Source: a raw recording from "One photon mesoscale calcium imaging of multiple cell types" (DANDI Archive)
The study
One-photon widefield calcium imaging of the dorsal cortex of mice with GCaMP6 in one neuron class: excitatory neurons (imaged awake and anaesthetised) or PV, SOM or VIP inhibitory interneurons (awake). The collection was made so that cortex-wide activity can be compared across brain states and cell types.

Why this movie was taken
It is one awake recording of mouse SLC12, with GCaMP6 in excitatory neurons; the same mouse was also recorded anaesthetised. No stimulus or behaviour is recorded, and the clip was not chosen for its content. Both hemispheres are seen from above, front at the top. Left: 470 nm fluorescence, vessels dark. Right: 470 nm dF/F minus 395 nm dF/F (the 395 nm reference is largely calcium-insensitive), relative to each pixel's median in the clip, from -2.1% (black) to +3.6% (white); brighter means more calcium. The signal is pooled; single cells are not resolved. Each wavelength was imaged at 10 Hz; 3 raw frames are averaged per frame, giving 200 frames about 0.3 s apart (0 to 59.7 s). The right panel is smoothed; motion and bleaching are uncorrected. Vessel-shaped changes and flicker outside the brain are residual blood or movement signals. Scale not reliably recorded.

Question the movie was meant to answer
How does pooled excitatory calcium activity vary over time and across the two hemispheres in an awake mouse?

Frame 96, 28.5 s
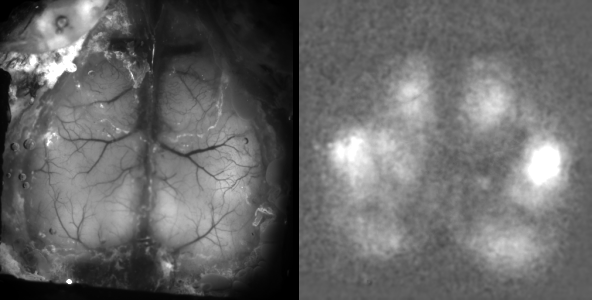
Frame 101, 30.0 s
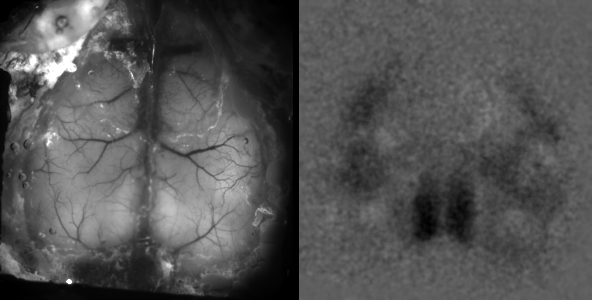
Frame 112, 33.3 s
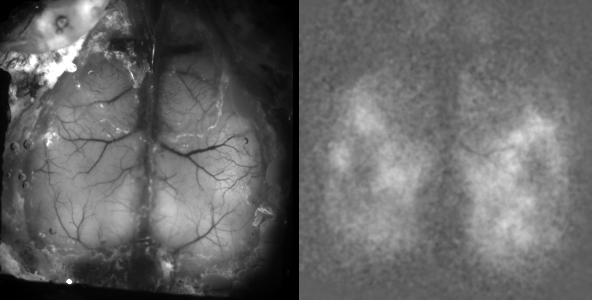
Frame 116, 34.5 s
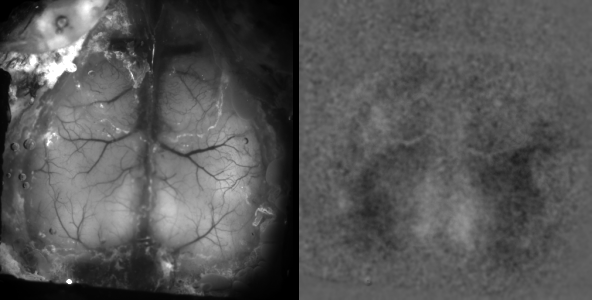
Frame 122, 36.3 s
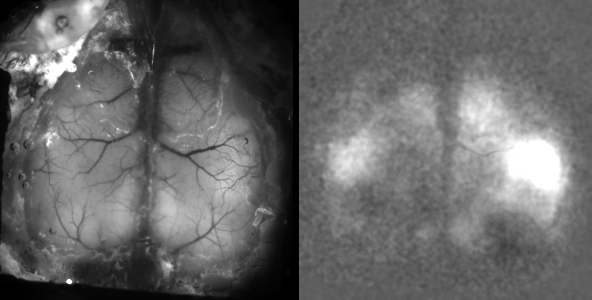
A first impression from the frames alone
Activity that fails for one frame and returns after 0.6 s, in several territories. From the frame-by-frame notes: anterolateral arcs are on at 24.0, lapse at 24.3 and are on again at 24.6 s; a frontal-lateral burst at 28.8 collapses at 29.1 and anterolateral cortex re-flares at 29.4 s; retrosplenial cortex dips at 34.2, rebounds at 34.5 (visible in the sheet) and dips at 34.8 s; it bursts at 42.6, halves at 42.9 and bursts equally at 43.2 s. Inference: these alternations could be cycles of a roughly 1.5-2 Hz population rhythm, or a faster rhythm aliased by 0.3 s frames. A delta-like network rhythm, breathing-linked drive or rhythmic orofacial movement are candidates. Breathing-related brain motion could imitate it.

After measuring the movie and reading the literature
Brief cortical lapses, clustered in one flickering bout
Patches of mouse cortex really do go quiet for a third of a second and light up again; most such lapses are what irregular activity would give, but those in a frontal-lateral band bunch into one short flickering bout whose regularity and cause are not shown.

First, what could not be tested: the 10 Hz data, the 395 nm frames themselves and behaviour are unavailable. Averaging three frames hides 3-4 Hz rhythms completely (0 of 24 strong injections detected at each) and can fold faster rhythms into slower ones, so breathing or licking cannot be ruled in or out. Averaging and sampling could make a faster rhythm look like one-frame lapses.

The lapses are real. All 4 of 4 sequences are visible: the frontal-lateral arcs fall from 2-3.5% to near zero and return, and retrosplenial cortex halves from 3.2-3.4% and recovers fully at frames 143-145. Both hemispheres agree, 470 nm alone shows the same sequences, and brain movement does not follow them. One dip, frame 117, is about half reference signal.

A sustained rhythm shared by several territories is not supported: 0 of 8 regions has a significant spectral peak. That search found most rhythms of 0.5 SD at 1.5-2 Hz but few of 0.3 SD, so a weak rhythm remains possible. Total lapses, 32 against 23.5 expected, lean high without being significant (p 0.067).

One part goes beyond chance. All 6 left-arc and all 5 right-arc lapses fall within 20 frames, 79-98. Random signals with the same memory, the same spectrum or the same burst of amplitude rarely or never do this, including after searching 40 tiles. The flicker is near 1.26 Hz, which could be 2.07 Hz aliased. Against calling it an oscillation: peak spacing is no more regular than chance (p 0.24, 0.34), its power is explained by a burst of amplitude (p 0.14, 0.12), significance depends on window length (p 0.087, 0.02, 0.30), and 470 nm alone gives 0.10 and only two lapses per side over threshold. The clustering test was chosen after seeing the frames. Retrosplenial lapses do not cluster (at most 2 in 20 frames), and a short retrosplenial bout at 189-200 fails correction.

Lapse clustering is significant in 0 of 5 other movies. So this is one bout in one mouse.

Best explanation: irregular switching among bilateral patterns, with one flickering bout in the arcs of unknown cause. Fast switching is already reported at 0.2-1 s in mesoscale calcium imaging (PMC10312965); the record reports neither lapses nor rhythm. What is left as possibly new is only the arc bout, which needs the 10 Hz data and a behavioural record.

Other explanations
1. Sustained 1.5-2 Hz rhythm in several territories. Against: 0 of 8 regions. Sensitivity, by region and phase: at 0.5 SD before averaging, 21/24 (1.5 Hz) and 17/24 (2 Hz) injections detected; at 1 SD 24/24 each; at 0.3 SD only 1/24 and 3/24. A weak rhythm is therefore not excluded. About 3%.

2. Brief true rhythm in the arcs. For: clustering, 1.26 Hz power. Sampled at 3.33 Hz, 1.26 Hz could also be an alias of 2.07 Hz (calculation). Against: regularity tests fail. About 15-20%.

3. Retrosplenial bout, frames 189-200 (alternation 1.37; single-region AR(1) p 0.02 left, 0.003 right). Fails across eight regions, p 0.12. About 4%.

4. Faster aliased rhythm (breathing, licking, whisking). Cannot be tested: 3-frame averaging hides it; at 1 SD, 0/24 injections at 3 or 4 Hz and 11/24 at 2.5 Hz were detected.

5. Motion. dx has a line near 0.67 Hz, but coherence at or above 0.5 Hz is below the 95% null in 16 of 16 region-axis pairs. Under 3%.

6. Blood signal: only part of the frame-117 dip. Under 3%.

7. Epileptiform events known in some Ai93 crosses (established knowledge): not formally tested; events are regional and at most about 4%.

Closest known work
PMC10312965 (opened): nearest. 'Rapid and abrupt shifts between cortical activation patterns at sub-second time scales', about 0.2-1 s, by mesoscale calcium imaging in maze-running mice. Same: fast switching among regional patterns. Differs: freely moving; the parts read give no lapse-and-return count or clustering. Left as possibly new: the clustering of one-frame lapses in the arcs, in one movie.

PMC11116703 (passages): retrosplenial activity by anaesthetic depth; cites Vesuna 2020 for a 1-3 Hz retrosplenial rhythm after dissociative drugs. Differs in state; no such rhythm shown here.

PMC10764905 (passages): same mouse label and imaging; passages read do not describe lapses.

Not opened: PMC8686110 (comment on the Vesuna rhythm); PMC12894671 (5 Hz oscillations in visual and retrosplenial cortex); PMC5368652 and PMC5915406 (respiration-coupled LFP rhythms).

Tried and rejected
- My first version said lapses show no excess and that aliasing would leave a line. Both were too strong: lapses cluster in the arcs, and 3-4 Hz is invisible after averaging.
- My first sensitivity control (0.3 SD, rsL only, added after averaging) was optimistic; replaced by a check.
- The lag-2 alternation test was tuned to 0.6 s and missed the slower arc flicker.
- Lag-2 autocorrelation lies slightly above AR(1) in arcs and retrosplenial (uncorrected p 0.04-0.08), without a side peak.
- Retrosplenial 0.9 Hz power at frame 131 is nominal (single-region p 0.003-0.02 in the 24-frame window), not followed up.
- Same-mouse anaesthetised pattern returns: 18 against 11.75, limit 18.5, borderline.
- First motion script failed.
- Not possible: 10 Hz data, direct 395 nm frames, behaviour.

